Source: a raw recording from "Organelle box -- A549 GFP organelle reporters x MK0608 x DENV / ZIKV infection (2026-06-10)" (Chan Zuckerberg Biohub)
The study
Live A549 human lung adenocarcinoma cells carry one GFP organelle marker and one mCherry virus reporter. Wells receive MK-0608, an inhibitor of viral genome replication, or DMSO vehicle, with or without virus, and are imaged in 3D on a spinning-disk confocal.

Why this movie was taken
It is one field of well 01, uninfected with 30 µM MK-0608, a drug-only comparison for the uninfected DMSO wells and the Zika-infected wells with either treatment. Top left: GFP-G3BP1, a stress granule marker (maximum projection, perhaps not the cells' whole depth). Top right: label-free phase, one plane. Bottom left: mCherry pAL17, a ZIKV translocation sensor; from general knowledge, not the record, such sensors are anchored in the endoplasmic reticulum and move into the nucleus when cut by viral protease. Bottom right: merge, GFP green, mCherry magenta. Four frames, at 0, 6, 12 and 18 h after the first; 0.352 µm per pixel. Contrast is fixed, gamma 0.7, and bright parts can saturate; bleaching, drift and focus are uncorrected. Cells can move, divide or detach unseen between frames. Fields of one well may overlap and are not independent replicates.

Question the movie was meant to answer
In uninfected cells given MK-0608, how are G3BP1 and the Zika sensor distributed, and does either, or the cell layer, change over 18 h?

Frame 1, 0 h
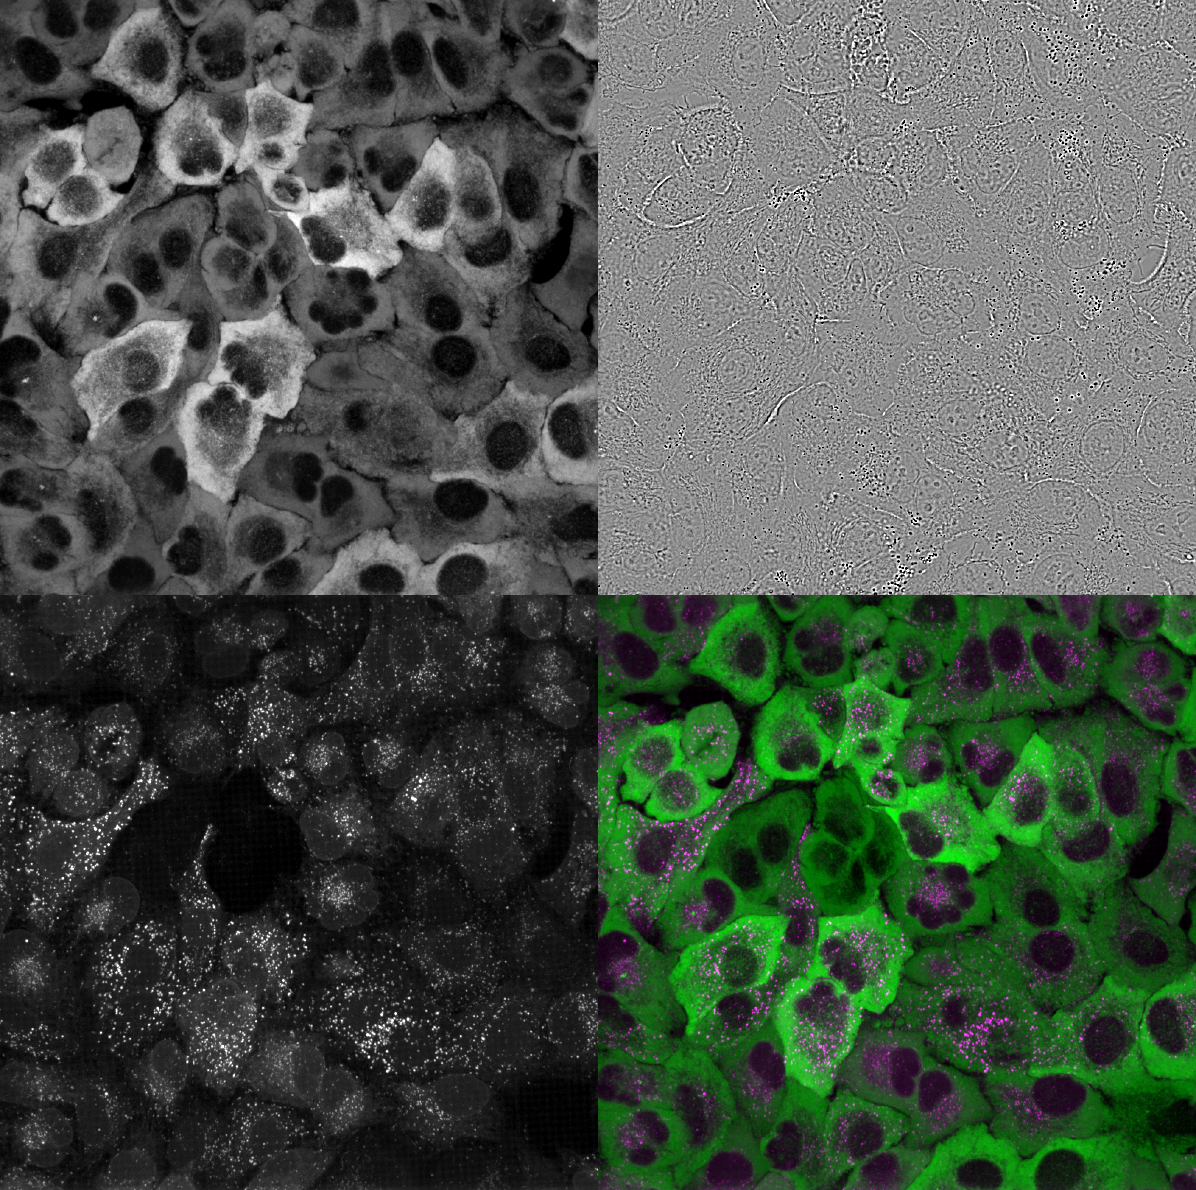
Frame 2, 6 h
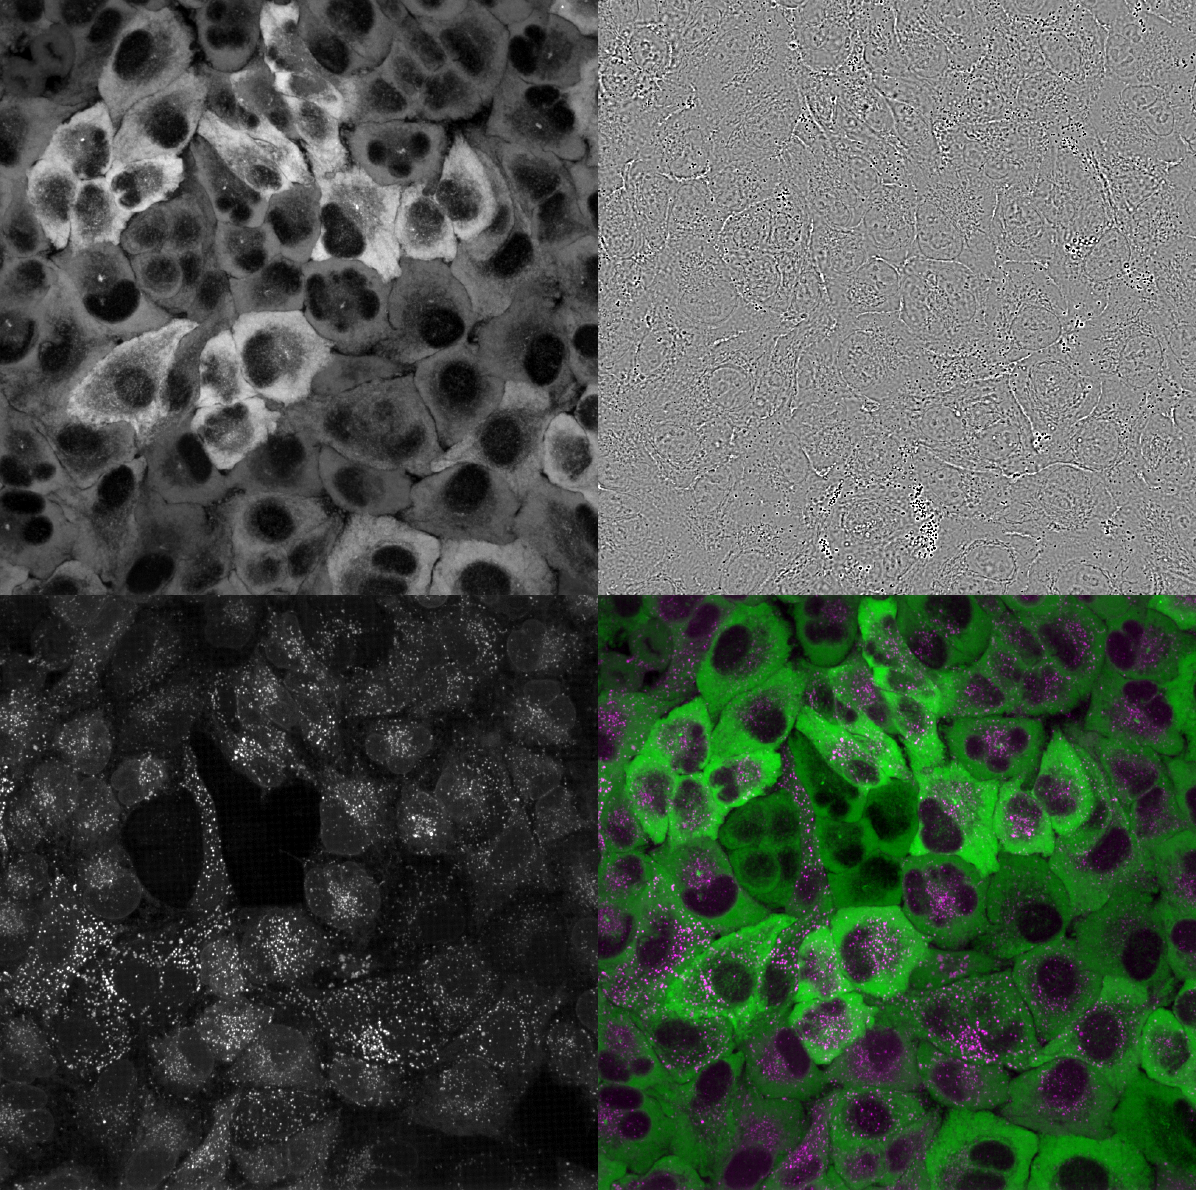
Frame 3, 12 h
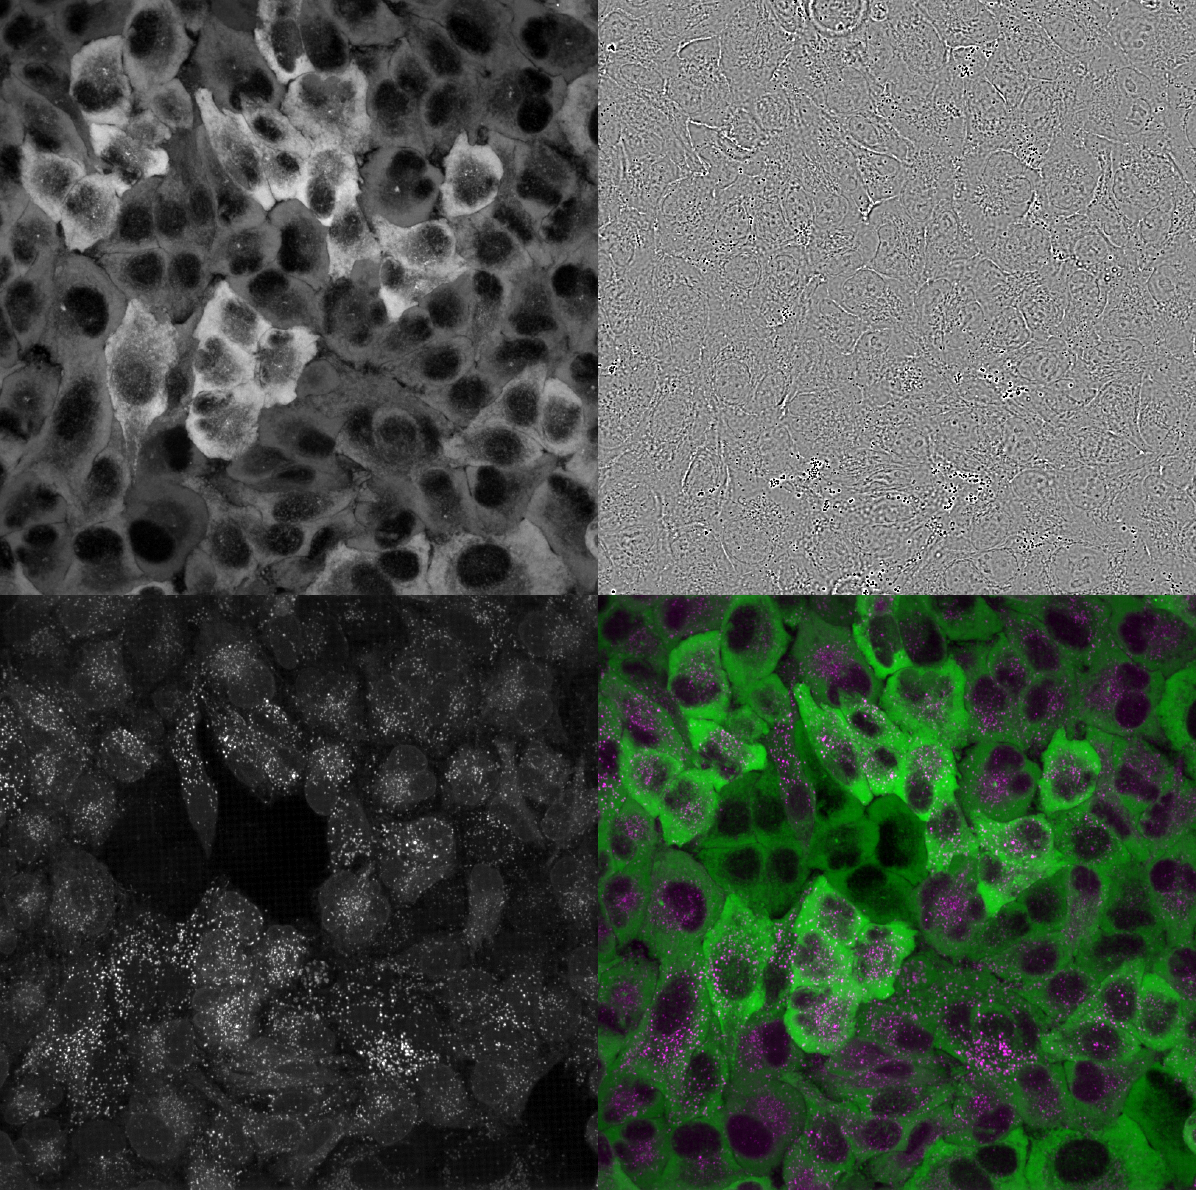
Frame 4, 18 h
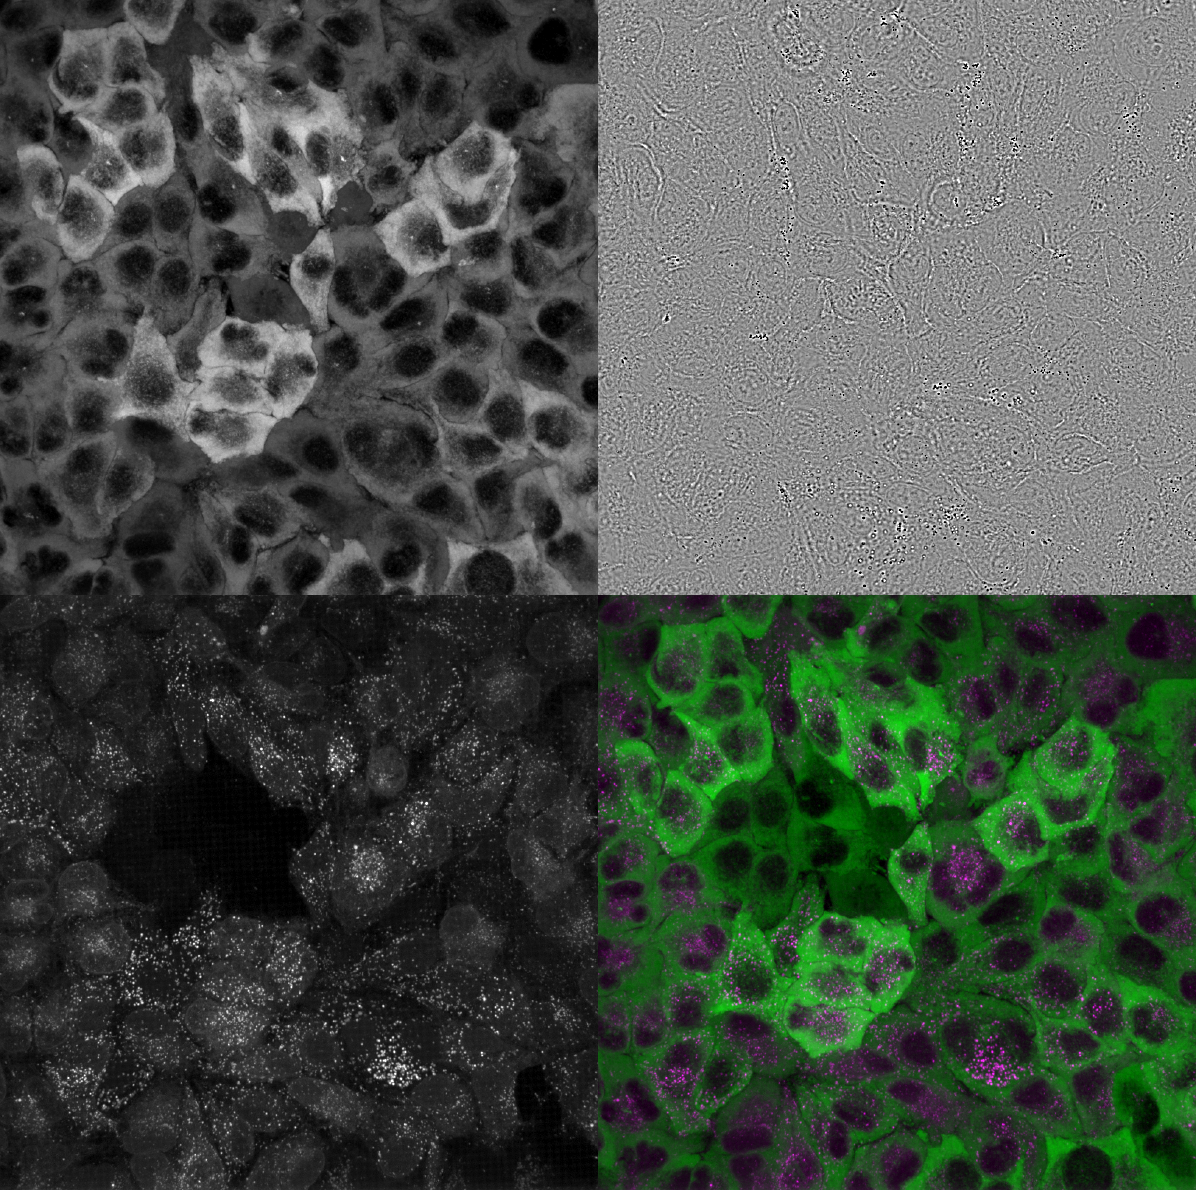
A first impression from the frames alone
Two neighbouring cell groups hold two distinct low sensor states, and neither visibly converts over 18 h. The frames show cells with normal-looking G3BP1 in which one group has a faint, uniform sensor signal without the usual puncta, and the other has none detectable. Each level survives probable divisions, spreading, and the two groups coming into direct contact. The faint group differs in pattern as well as level: it lacks puncta. This suggests (inference) that puncta form only above an expression threshold, or that the construct was lost or silenced to different degrees in two lineages. Either way these cells would be blind to infection and could be scored as falsely negative.

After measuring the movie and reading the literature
Neighbouring cells keep dim or absent sensor levels
In one small patch of a layer of engineered lung cells, a dim group carries about one-fifth of the usual red virus-sensor signal and its neighbours almost none at all four times over 18 hours, most simply explained by uneven reporter expression within cell families, although the cause was not tested.

Most of these A549 cells carry an mCherry Zika sensor as a haze with bright puncta. The first reader saw a central patch where one group is faint and smooth and its neighbour is empty.

What cannot be shown comes first. There is no tracking between 6 h frames, no sensor DNA or RNA, and no sensor-free control for autofluorescence, so cause and descent are inferred.

Seen. In this one patch, 13 of 14 faint discs read at least 8 units and 15 of 16 null discs below 5.5, over four frames; the main population centres near 64. Group means hold at about 12-13 and 2-3.5. The discs come from about eight cells and are not independent. The step follows a cell outline, and identical pixels change level when the occupant changes. GFP is similar in both groups. Faint nuclei rise from two to four by 6 h, consistent with division; none is clear in the null group.

Against the first reader. The null group is not one level: it spans 1.2 to 7.0, overlapping the lowest faint disc, and 3 of 16 discs exceed the cell-free gaps. Faint cells do have puncta. Compared with typical cells dimmed in software, 12 of 14 faint discs have low spot counts, at or below the 28th percentile, while four have ordinary or high spot signal. Across other cells puncta scale with haze without a threshold. At 18 h, two of four cells where the null group had been show flat, dim GFP, unexplained.

Against my reading. In 13 of 14 discs the faint nucleus is dimmer than its cytoplasm, opposite to typical cells. Autofluorescence or spill may therefore supply part of the faint signal, and I lowered the probability to about 70%.

Repeats. Low-sensor nuclei appear in 4 of 4 other uninfected fields, with and without drug, at rough counts of 1-3 per class at 0 h; the paired pattern was recognised in none. Discrete classes are undecided: two components fit better than three, but a third would be missed half the time.

Processing. Projection and spill can brighten dim cells, clipping hides the lowest signal, and resizing blurs puncta; none easily makes a step that moves with cells.

Known. The record has no paper. PMC4274012 already follows two-reporter cells whose low expressers give low daughters, with independent silencing. What remains is one more example in this sensor population, with a practical caution: sensor-negative cells should be scored as uninformative. Blindness to infection itself is untested.

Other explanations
1. Faint signal is largely autofluorescence or light from bright neighbours, so the faint group may also be nearly sensor-free: about 20%. For: nuclei dimmer than cytoplasm, 13 of 14; other dim cells also have cytoplasm/nucleus 1.30 in the 8-14 bin. Against: sharp border, and the null neighbours in the same layer lack it.
2. Puncta need an expression threshold: about 10%. For: 12 of 14 faint discs have a spot count at or below the 28th percentile of dimmed cells. Against: puncta/diffuse ratio is 0.15-0.31 from 4 to 200 units without a step (0.61 below 4, contaminated); 30 other dim nuclei have median 0.30 v 0.22 in typical cells, but the gallery shows neighbour spill.
3. Focus, cell height, illumination, fixed pattern: under 5% as the whole cause. Height was not measured.
4. Drug effect: under 3%; low cells also occur in DMSO.
5. Switching between frames: not testable.
6. Blindness to infection: plausible for null cells, untested for both; no low cell was followed through infection.

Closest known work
PMC4274012 (opened at passages), the nearest: clones with two stable fluorescent reporters; by time-lapse, mothers and siblings keep essentially the same colour for 3-4 cell cycles, low expressers give low daughters, and silencing of one reporter is independent of the other. Same: persistent low and negative levels with the second reporter unaffected. Left as new: only that such cells occur in this A549 Zika sensor population, and a weak hint of too few puncta in one dim group.
PMC13160120 (opened at passages): barcoded HIV-1 clones keep stable clone-specific bimodal expression while single cells switch. Differs: viral LTR, T cells.
PMC9640912 (opened at passages): ER-anchored flavivirus protease sensor with nuclear release in U2OS; no sensor-negative clones in passages read.
PMC12336820 (opened at passages): related lentiviral sensors; no matching result in passages read.
PMC3931630 (opened at passages): mCherry cut from fusions stays fluorescent in lysosomes; a possible source of puncta, not tested here.

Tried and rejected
Mixture models for discrete classes: no third class, low power (28/60). Puncta versus diffuse level: roughly proportional, spill-contaminated in dim cells. Cell-free gaps: two usable at 0 h (3.0, 3.2); two others read 14.3 and 37.9 and are contaminated; at 18 h GFP-dark areas are mostly nuclei. Fixed pattern: a grid and a stripe near x=153 exist, but identical pixels change with occupant. My earlier statement that faint nuclei are as bright as cytoplasm was wrong and is withdrawn. Infection blindness: not testable; D6 movies not opened (limit of five).
Could the processing produce it? GFP is a maximum projection; the projection of mCherry is not stated, and a projection can add light from overlapping neighbours to dim cells and hide height. Resizing blurs small puncta; black-point clipping makes 'none' an upper bound and can shift the lowest levels and the spacing of groups. These cannot readily make a sharp step that moves with the cells.

